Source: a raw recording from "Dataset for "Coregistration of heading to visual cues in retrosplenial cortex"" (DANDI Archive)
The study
The authors image calcium activity in posterior dysgranular retrosplenial cortex of awake, head-fixed mice inside a round, air-floated chamber with visual cues on its wall, and ask how this cortex aligns the sense of heading with visual landmarks. Local excitatory neurons or incoming axons are imaged while heading relative to the wall is changed in different ways.

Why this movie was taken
One of many recordings, not selected for its content. A motor turns wall and floor around the mouse; the stars-and-bars pattern repeats every 180 degrees. This is the first rotation block, lit according to the protocol. Excitatory neurons express GCaMP6s (Slc17a7-Cre; female mouse); brightening reports calcium rises from firing. Single two-photon fluorescence panel, 1.36 µm pixels, cropped to the centre. 150 frames, 0-59.6 s, 0.4 s apart, each averaging 4 raw frames (timed at 10 raw frames/s as in the paper; the file states about 20). Full turns back to the starting heading end at 8.2, 16.1, 24.1, 32.2, 40.2, 48.2 and 56.0 s; cue positions were not recorded. Sideways motion was corrected, focus shifts remain; light smoothing, fixed contrast.

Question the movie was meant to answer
Does the activity of individual neurons relate to heading relative to the wall, and if so, how does it relate to a pattern that repeats within each turn?

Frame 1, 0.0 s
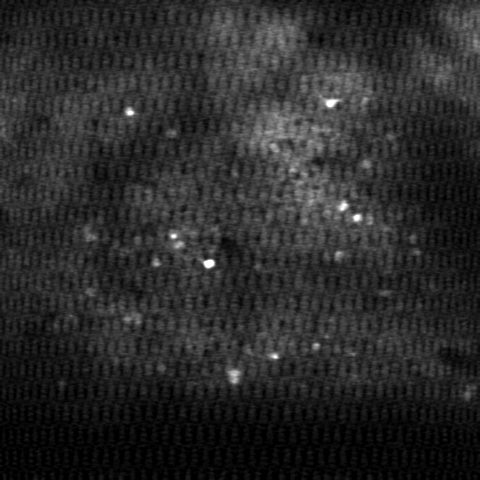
The excitatory neurons of this retrosplenial cortex are caught with only a sparse subset bright: about a dozen compact, soma-sized spots stand out, a few intensely, while most cells are indistinguishable from the background. GCaMP6s brightens when spikes let calcium in, so these cells may have fired within the last second or two, but one frame cannot separate them from cells that are bright at rest through high expression. The diffuse glow between them probably comes from dendrites, axons and out-of-focus cells; dark gaps may be blood vessels, and the regular fine texture is imaging noise, not tissue.

In other work, retrosplenial cortex combines visual landmark input with head-direction signals from the anterior thalamus. Here the head is fixed, so turning the wall and floor changes heading relative to the cues without the vestibular signals of a real head turn; vision and perhaps stepping must supply the cue. Each turn takes about 8 s and the pattern repeats every 180 degrees. A neuron driven by the local pattern should therefore fire twice per turn, roughly every 4 s, whereas one that resolves the ambiguity and holds a unique heading should fire once. GCaMP6s decays quickly enough to tell these apart, if the rotation is fairly steady.

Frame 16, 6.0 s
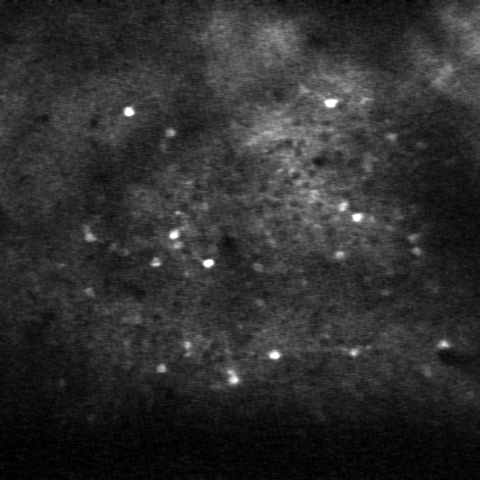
Most of the brightest neurons stay bright throughout these six seconds, about three quarters of a turn, so their brightness probably reflects high expression, possibly with filled nuclei, or sustained firing rather than brief heading-locked bursts. Small dark holes in the glowing neuropil are probably cell bodies or nuclei holding little indicator.

The clearest change comes between 4.8 and 6.0 s, along the lower edge of the tissue. One cell to the left of the double cell is dim until 4.4 s and bright by 5.2 s while the dark holes stay as they were, so it probably fired. By 6.0 s a cell beside the dark gap lights within 0.4 s, a thin process emerges near the double cell, and the diffuse neuropil brightens by about a tenth. This could be the start of a shared calcium rise, but a small focus change may contribute to single cells. If rotation is steady, pattern-driven cells active near 5 and 6 s should also have fired near 1 and 2 s; both were dim then. One partial turn cannot establish tuning; the next turns must show whether they brighten again at the same phase.

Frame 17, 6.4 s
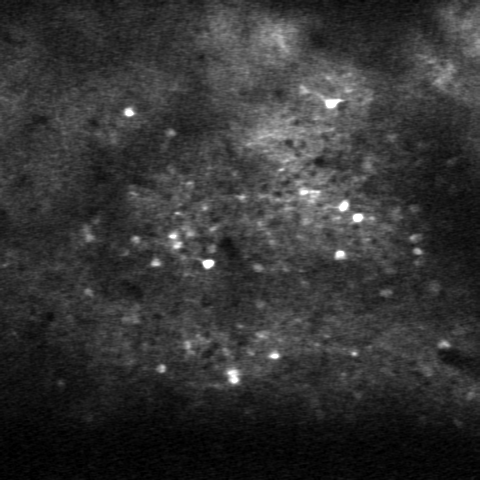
The cortex moves through the focal plane within these 0.4 s, just as a broad calcium rise seems to spread through it. The diffuse neuropil, already brighter at 6.0 s, is now about a fifth above its earlier level across the whole tissue, including areas with no visible cells. In other work, movement and arousal go with broad cortical excitation (PMC10238096) and movement with axial shifts of several micrometres (PMC7318612), so the mouse probably stepped or braced.

A slightly different layer of each neuron is now in view. The bright upper neuron shows dendrite-like processes on both sides of its soma, a new soma-sized spot with a short process appears mid-field, and the dark holes are rearranged. Back-propagating spikes could light a dendrite, but firing would not move unlabelled holes. Three cells to the right, below the new spot, brighten or enlarge and could include real calcium rises, but this frame cannot separate the two causes.

The cell beside the dark gap and the upper member of the left-hand pair dim by about a quarter, which either focus or GCaMP6s decay could explain. The lower-edge cell that rose near 5 s is also fading, which suits its having fired.

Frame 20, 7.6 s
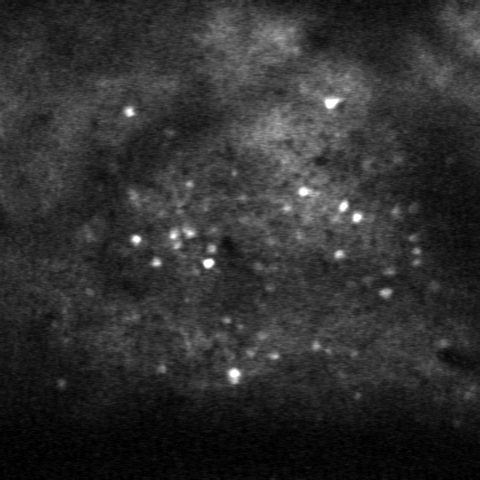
The tissue is still moving through the focal plane, but one neuron now looks like a plausible case of real firing. At the left of the central group, a cell that was faint at 6.4 s becomes bright by 6.8 s and stays so through 7.6 s. A fast rise and slow decay is what a GCaMP6s burst should give, and the dark holes had changed little by 6.8 s. Focus could still contribute.

The upper neuron then loses its left-hand process, the mid-field neuron's process shrinks as its soma rounds up, and the holes blur by 7.6 s. These changes, with the dimming of several lower-edge cells, point to a further shift in depth. A cell at lower right brightens gradually, which either cause could explain.

The left cell's rise falls about five-sixths of the way through the turn. If rotation is steady, pattern-driven firing should return near 10.8 s and again near 14.8 s; firing for one unique heading, only near 14.8 s.

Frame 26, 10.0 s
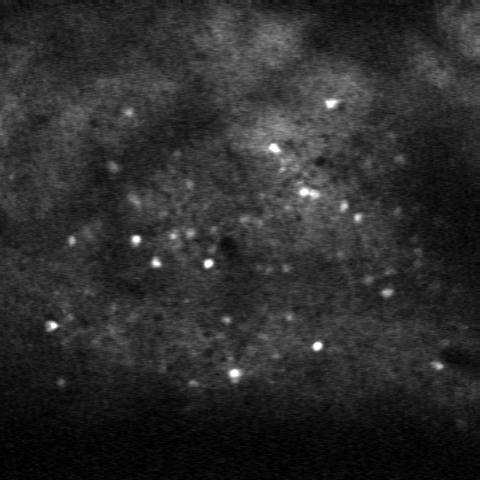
One neuron probably fires just as the tissue settles: a cell in the brighter neuropil between the upper and mid-field neurons lights up within 0.4 s, by 10.0 s, while neighbouring cells and dark holes barely change. A neuron at the lower right, dim at 8.4 s, brightens from 8.8 s and holds, as does one at the far lower left from about 9.2 s. Both are plausible GCaMP6s bursts, though less cleanly separated from focus.

Around 8.0-8.4 s the plane shifts again: the upper neuron's left process returns, and the cell left of the central group dips for one frame together with the mid-field neuron and others. It recovers by 8.8 s and stays bright to 10.0 s. A signal held for more than three seconds is not the fast rise and slow decay I expected, so its rise at 6.8 s was probably refocusing or prolonged firing.

The new cell lights about a quarter-turn into the second turn. Pattern-driven firing should recur near 14 and 18 s, unique-heading firing only near 18 s. A cell by the dark gap brightens too, but it lies about 30 µm from the one that lit there at 6.0 s, so it does not count as a half-turn repeat.

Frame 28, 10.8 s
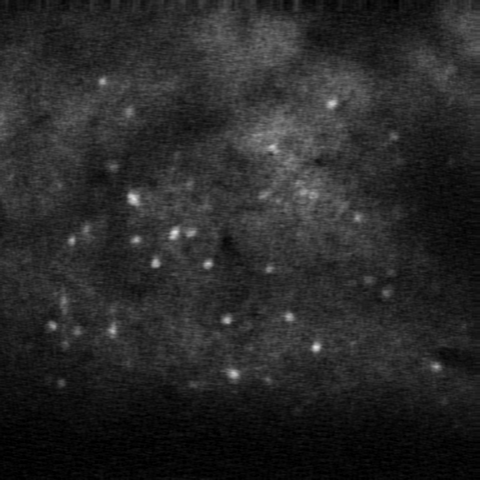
The cortex is again shifting in depth, and this time far enough to bring a partly different set of neurons into the plane. The central dark gap, probably a vessel, narrows, the neuropil holes blur by 10.8 s, and many bright cells dim together while others come into view, including spots at the upper left and a thin process at the lower left. The mouse probably moved again.

The cell I proposed as firing at 10.0 s is still bright at 10.4 s but falls to a faint remnant by 10.8 s, faster than GCaMP6s usually decays, so its loss is probably focus and its rise is no longer secure evidence of firing. The mid-field pair fades even sooner.

The elongated neuron above the left group brightens by 10.4 s and stays prominent despite the general dimming. Firing could contribute, but its timing matches the shift. The left-group cell predicted to return near 10.8 s dims instead, which cannot argue against pattern-driven firing while the plane moves.

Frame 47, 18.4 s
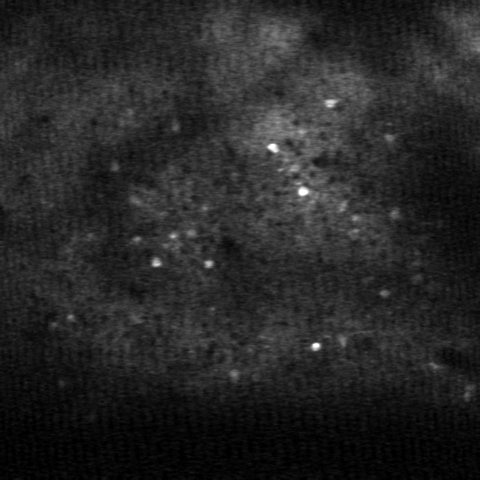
The tissue returns close to its earlier depth, slips once more around 13.2-14.0 s, then holds well, and several neurons now look persistently bright rather than briefly active. By 12.0 s the dark holes are sharp again and the cell between the upper and mid-field neurons is back; it stays bright through 18.4 s apart from a shallow dip during the slip. Its appearance at 10.0 s was therefore probably refocusing, and its near-steady signal shows neither once- nor twice-per-turn modulation, although it is bright enough to saturate the display.

During the slip the lower-right soma falls to less than half and recovers by 14.8 s, left-hand cells dip with it, and two cells along the lower tissue light as the holes change. The neuropil rises by under a tenth at the same time. The mouse probably moved, so little here can be read as firing. The elongated left neuron fades over the interval, favouring focus over firing at 10.4 s.

The left member of the mid-field pair shrinks and dims by 16.0 s, then brightens by 17.2 s and holds to 18.4 s, while its brighter neighbour changes little. However, its partner disappears and the upper neuron reappears with side processes, so focus may contribute. Being bright at 12.0-14.4 s too, it cannot yet distinguish pattern from unique-heading tuning.

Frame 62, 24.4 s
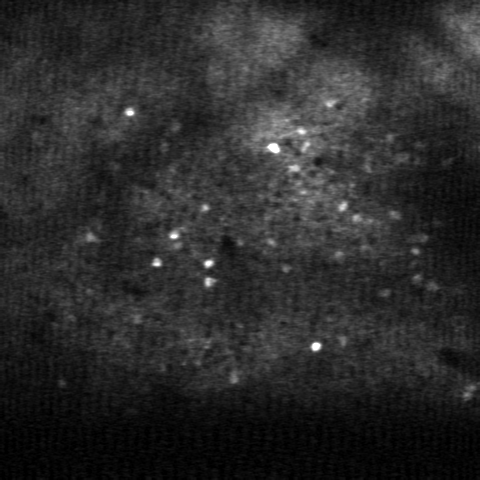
Several neurons probably fire at different times here, and between about 21 and 24 s the dark holes stay in place, so depth alone is a poor explanation. A cell just above the mid-field neuron lights within 0.4 s at 22.0 s, holds to 22.8 s and fades by about half by 24.4 s, a convincing GCaMP6s transient. It was dim half a turn and a full turn earlier, which already argues against both kinds of tuning. One above the left group follows a similar but weaker course. Two bright left-hand cells also strengthen by 22.8 s, so they are not perfectly steady references, and somata appearing near the dark gap suggest slow drift.

The upper-left cell brightens gradually from 20.8 to 22.8 s and stays bright. It is the cell that was bright in the first eight seconds, and the holes again resemble that early plane, so refocusing may explain its return.

The mid-field candidate from 18.4 s fades almost to background by 24.0 s, consistent with decay after firing. One turn earlier it was bright at the phases where it now fades, which argues against stable heading or pattern tuning. The cell between the upper and mid-field neurons dims by 20.4 s, recovers, dips and brightens again by 24.4 s, with no obvious 4 or 8 s rhythm.

Unique-heading tuning of the 22.0 s cell predicts another response near 30 s, pattern tuning also near 26 s.

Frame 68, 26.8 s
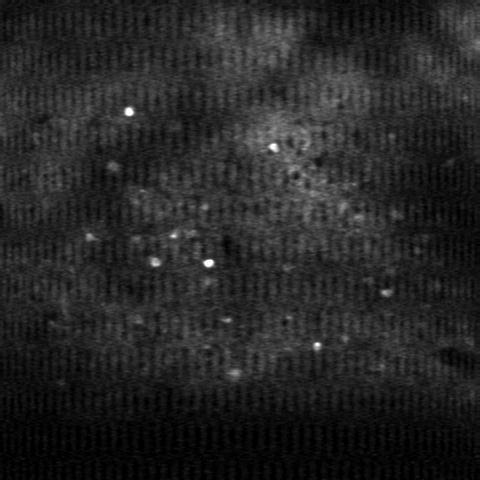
The cortex shifts in depth again early in the fourth turn, with a brief broad brightening of the neuropil of about a tenth that peaks at 25.2 s and is gone by 26.4 s, so few of these changes can be read as firing. The mouse probably moved. At 24.8 s the lower-right soma dims while a cell beside it appears for one frame. By 25.6 s the process-bearing cell near the upper neuron and the mid-field group have faded together and the dark holes are rearranged. Two distant cells, one right of the mid-field group and one at the lower edge, peak together at 25.6 s and then dim; firing is possible, but the shared timing favours focus.

The left pair also separates: its upper cell brightens by 25.2 s and holds while its partner fades. With the lower-right soma weakening too, these cells are not reliable depth references.

The upper-left cell dips by about a third at 24.8-25.2 s, with the shift, and otherwise stays bright. Such a brief dip is not a heading trough, so the cell gives no support for pattern tuning. The cell that lit at 22.0 s keeps fading and does not return near 26 s, as pattern tuning would predict. Striped interference from 26.0 s makes faint cells hard to judge.

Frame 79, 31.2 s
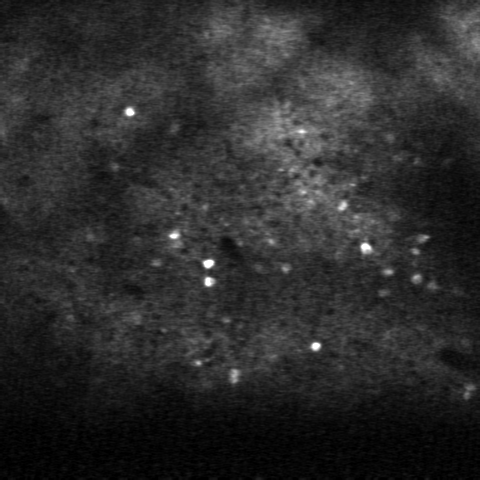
Several neurons probably fire in succession here, while a slow change in depth or tilt also alters which cells are in view. In the brighter neuropil, the cell prominent at 26.8 s fades steadily, almost to background by 29 s, about the rate expected of GCaMP6s decay. A neighbour just below it lights up within 0.4 s at 28.8 s and fades over the next 2 s, a convincing transient shape. It lies within about 7 µm of the cell that lit at 22.0 s and may be the same neuron; a gap of 6.8 s would fit neither a full nor a half turn. The 22.0 s cell itself shows no return near 30 s, so unique-heading tuning gains no support.

A soma to the lower right rises faintly by 30.0 s and strongly at 31.2 s, but two other cells and the diffuse neuropil step up in that same frame, so a small movement or a shared rise could be involved. The bright upper-left cell and left pair hold nearly steady from 28.4 s, arguing against a large focus jump. Left-hand cells fade as a right-hand cluster gradually appears, so drift is still likely.

The upper-left cell has now been bright for about a full turn, which weakens unique-heading tuning too. If heading drives the 28.8 s cell, pattern tuning predicts firing near 32.8 and 36.8 s, unique-heading tuning only near 36.8 s.

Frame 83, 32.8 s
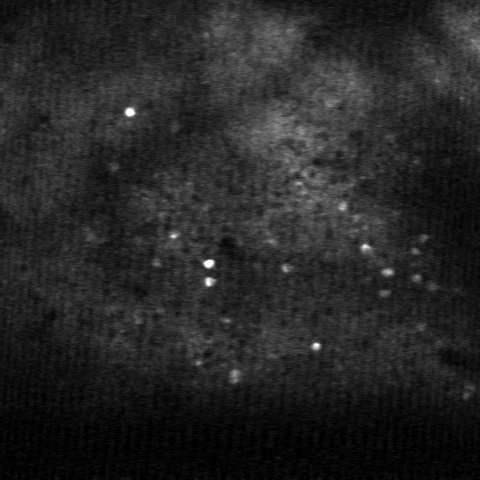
Two neurons at the lower-right side of the brighter neuropil, including the soma that rose by 31.2 s, stay bright to 31.6 s, drop together by 32.0 s, then remain dimmer. A calcium decay could run at this pace, but the shared step, with left-hand and far-right cells and the neuropil also fading, points to some depth change. Because a cell below this pair nearly holds while many dark holes persist, the shift is probably small or a tilt. The neuron with a side process in the brighter neuropil, distinct from the upper neuron of the first seconds, fades by about a third per frame from 30.8 to 32.0 s. GCaMP6s decay could manage that, so firing and focus both remain possible.

The fourth turn ends here, and no clear transient appears in the brighter neuropil by 32.8 s, so pattern tuning of the 28.8 s cell gains no support; a slightly later response remains possible. The upper-left cell is still bright after about ten seconds, but its centre saturates the display, which could hide modest modulation, so its apparent steadiness is weaker evidence than I implied.

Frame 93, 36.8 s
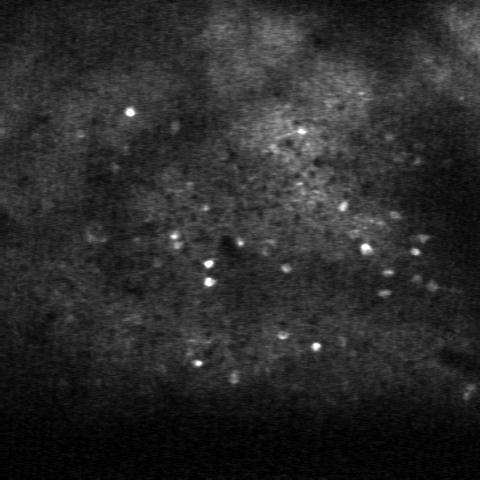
The cortex probably makes one quick movement at the end of this interval, and the most striking rise comes with it. At 36.4 s the left pair, the lower-right soma and several other cells dip together by a quarter or more, and by 36.8 s they recover while the diffuse neuropil brightens by about 6%. In that step a neuron on the lower-right side of the brighter neuropil goes from dim to very bright and the soma above it rises too. Firing is possible, but the rise is not isolated from movement. This pair was last bright near 31.2-31.6 s, again as the neuropil stepped up, and a gap of just over 5 s fits neither once- nor twice-per-turn firing.

Elsewhere, a slow depth change probably explains much of the turnover. The side-process neuron's core returns by 33.6 s, fine processes appear near the pair by 35.6 s, and cells beside the central dark gap and along the lower tissue emerge gradually around 34-35 s and persist, although interference obscures their onset. A far-right cell dims gradually as its neighbour brightens.

I see no return of the 28.8 s transient at 36.8 s, so unique-heading tuning of that cell gains no support either.

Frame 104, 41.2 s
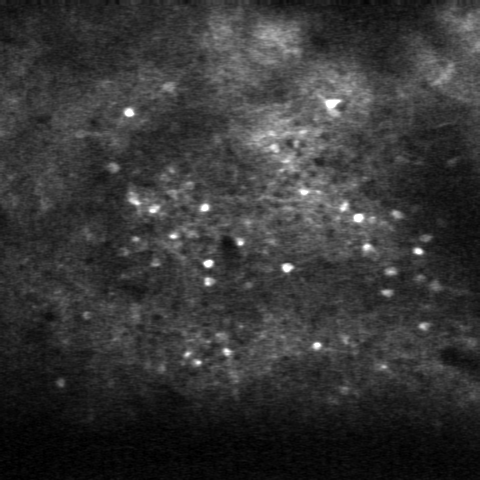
A broad rise in activity probably sweeps this cortex just after the fifth turn ends, and a depth shift follows within a frame or so. The diffuse neuropil climbs by about an eighth at 40.8 s, while dark holes on the left and along the lower tissue are still in place, and by about a quarter at 41.2 s, even between visible cells. Shared firing during movement or arousal would explain this; other work couples such states to broad cortical excitation (PMC10238096).

Between 40.4 and 41.2 s neurons on both sides brighten with it: the triangular, probably pyramidal soma in the upper tissue, which is the upper neuron that dominated the first ten seconds, several on the left, and others below the central neuropil and along the lower edge. By 41.2 s the holes begin to change and the neuron with the side process weakens, so refocusing contributes to single cells. The upper-left cell changes little, so the shift is still small or a tilt.

Earlier, the lower-right pair fades over about 2 s after 36.8-37.2 s, a pace that suits GCaMP6s decay. But the pair relights at 40.8 s with the neuropil, as it has before, so it follows these episodes better than heading.

If the broad rise is calcium, it should now decay over a few seconds; refocused cells should persist or switch together. Landing at a turn's end does not by itself make this a heading response.

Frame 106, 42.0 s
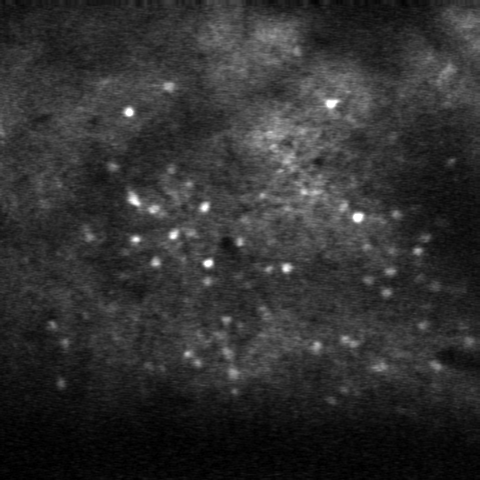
The broad calcium rise is now decaying while the cortex keeps moving through the focal plane. The diffuse neuropil falls smoothly from about a quarter to about a sixth above its earlier level by 42.0 s, a plausible pace for GCaMP6s, even though the dark holes scramble at 41.6 s and recover only partly. A signal that fades steadily through a changing plane is better explained by shared calcium than by focus.

Single cells are less secure. Within 0.4 s the small soma in the central neuropil loses more than half its signal, too fast for ordinary GCaMP6s decay, and new cells appear along the lower tissue in the same step. By 42.0 s some holes sharpen and two somata flanking the vessel-like gap from below recover, but many lower-edge newcomers remain, so the tissue returns only partway.

The triangular soma stays bright without obvious decay, as a well-focused bright cell or a sustained response could. On the left, one neuron brightens by 41.6 s and holds, and neighbours follow by 42.0 s. Their staggered onset allows for firing, but the plane was shifting throughout, so none is secure evidence for heading or pattern tuning.

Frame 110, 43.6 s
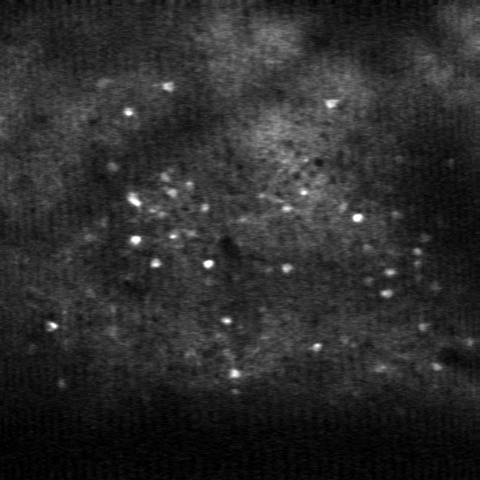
The cortex makes one more step in depth and then nearly settles, while the broad calcium rise keeps fading. The neuropil is only about 8% above its earlier level by 43.6 s. By 42.4 s several left-hand somata and cells along the lower tissue dim together, while the vessel-like gap lengthens, the dark holes rearrange and other somata enter the plane, so much of this turnover is still refocusing. In the same step, a central-neuropil neuron appears with thin processes, probably dendrites lying in the plane, and both last to 43.6 s. The small soma above it returns, probably the one weakened at 41.6 s.

The long-bright upper-left cell dims gradually rather than at the step, and the triangular soma holds until 43.2 s before it starts to weaken. Separate, slow courses like these allow for calcium decay as well as drift.

One lower-edge soma below the gap brightens further, peaking by 43.6 s while many neighbours hold and the neuropil falls. It may be firing, but the holes are still sharpening, so drift remains possible. Pattern tuning would predict a return near 47.6 and 51.6 s, unique-heading tuning only near 51.6 s.

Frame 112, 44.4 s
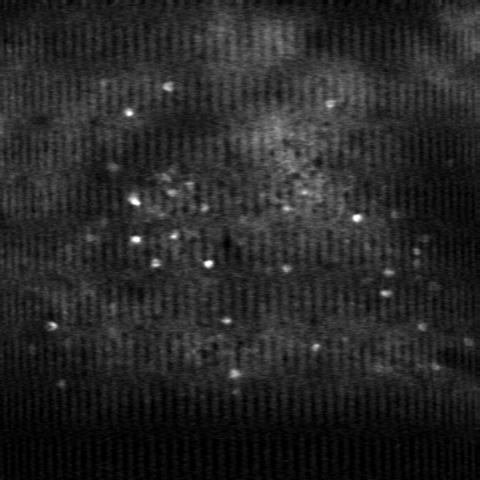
The broad calcium rise ends here, with the neuropil back at its earlier level by 44.0-44.4 s although the tissue has not returned to its earlier plane, and no neuron starts a clear new transient. Nearly every visible soma stays in place, but many dim together by 44.4 s, on both sides of the field. Shared GCaMP6s decay can explain part of this. The central-neuropil neuron's thin processes also fade, the vessel-like gap narrows, and the triangular soma becomes smaller and rounder, as when the plane cuts a different part of the cell, so a slight slip in depth is likely too. Striped interference strengthens in the same frame and adds to the faint-cell dimming.

The lower-edge soma below the gap holds at 44.0 s, then dims by 44.4 s. GCaMP6s decay could begin this way, but its neighbours dim too, so it does not confirm firing.

If rotation is steady, the mouse has just passed the half-turn, facing the same pattern as near 40.2 s. Pattern-driven activity behind the 40.8-41.2 s brightening should therefore recur by about 45.2 s; none is evident yet.

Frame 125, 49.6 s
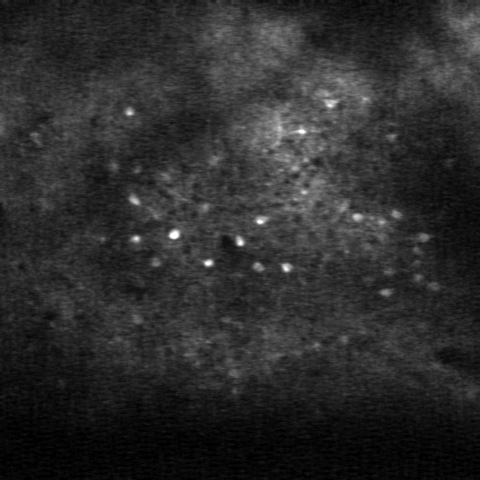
The cortex drifts slowly in depth or tilts for several seconds, and a new broad rise seems to begin at the end. Somata along the lower tissue and one upper-left cell fade as cells around the vessel-like gap and at the right emerge. A neuron just above and right of the gap shows this best: a thin process and small tip appear by 47.2 s, then the soma enlarges and the process shortens by 49.6 s, as if the plane slid from dendrite to cell body.

A left-hand cell is a better candidate for firing. It strengthens slightly by 48.0 s, then brightens strongly by 49.6 s while its close neighbour stays dimmer. But the neuron with the side process, the triangular soma's corners and cells by the gap also sharpen then, so focus may contribute. At 49.6 s the diffuse neuropil steps up by about a tenth before the dark holes clearly change, as at 6.0 and 40.8 s.

No broad rise recurs at 45.2 s, and the lower-edge soma fades through 47.6 s, giving pattern tuning no support. Cells brighten just after the turn ends at 48.2 s, as after 40.2 s, but turn-linked bracing could shift focus similarly. For the left-hand cell, pattern tuning predicts returns near 53.5 and 57.4 s, unique-heading tuning only near 57.4 s.

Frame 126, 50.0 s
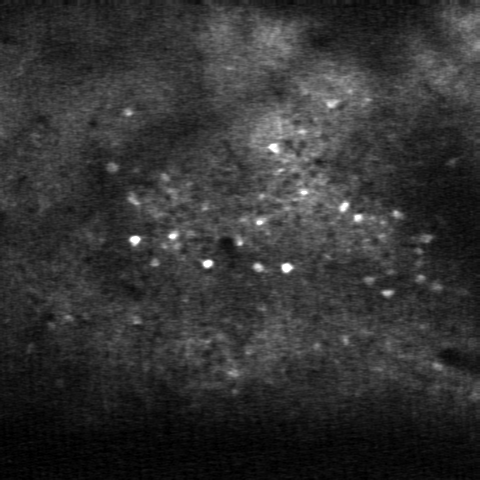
The cortex makes another quick step in depth or tilt while the neuropil brightens again, to about a fifth above its level a second earlier. As after 40.4 s, the diffuse signal began to rise a frame before the dark holes changed, so a shared calcium rise with movement or arousal probably accompanies the shift. Within 0.4 s the neuron with the side process loses its bright core, the triangular soma loses its sharp corners, and the cell beside the vessel-like gap dims. New dark holes sharpen in the neuropil nearby, which firing could not produce.

In the same step, a soma lights up just below the upper neuron, where a cell was bright from about 10 to 28 s, and another on the lower-right side of the brighter neuropil, which has lit at several earlier shifts. Either could be firing, since GCaMP6s can rise this fast, but the shared timing and history favour refocusing. Two somata below the gap brighten modestly, so they are better centred or more active.

On the left, my firing candidate from 49.6 s dims by about a quarter as a neighbour brightens. GCaMP6s decay could run at this pace, so firing is still possible, but the shift makes it weak evidence.

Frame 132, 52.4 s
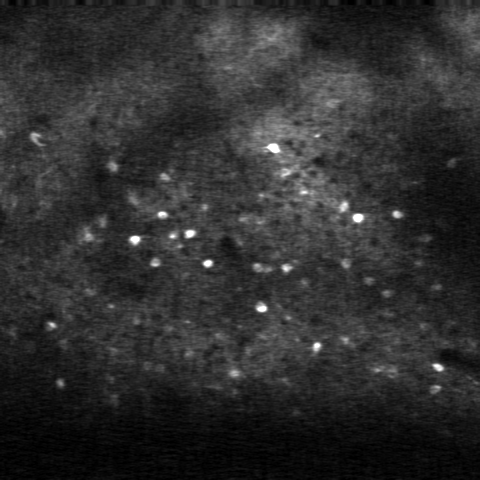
The cortex completes its step in depth by about 50.4 s and then holds the new plane well, while the neuropil stays 15-20% brighter, as prolonged movement or arousal could sustain. A soma well below the vessel-like gap and two by the far-right vessel appear together with the step and stay visible, while the triangular soma fades and a hooked process emerges at the upper left, all better explained by refocusing than by firing. The soma that lit below the upper neuron at 50.0 s also persists, supporting refocusing there.

A few neurons change on their own schedule while the holes stay put. The lower-right soma, bright for much of the earlier movie, brightens gradually from 51.2 to 52.4 s. A left-hand cell and a soma right of the central neuropil strengthen around 52.0 s, so firing is plausible. The soma right of the gap dims over about 2 s, as GCaMP6s decay would, but its outline also changes.

The lower-edge soma that peaked at 43.6-44.0 s brightens to a second, smaller peak at 51.6-52.0 s, one turn later, having faded through 47.6 s, as unique-heading tuning would predict. But it stayed dim at the same heading near 35.6 s and also tends to brighten after depth shifts, so one repeat is weak support. For the other late rises, near the half-turn, pattern tuning predicts a return near 56 s.

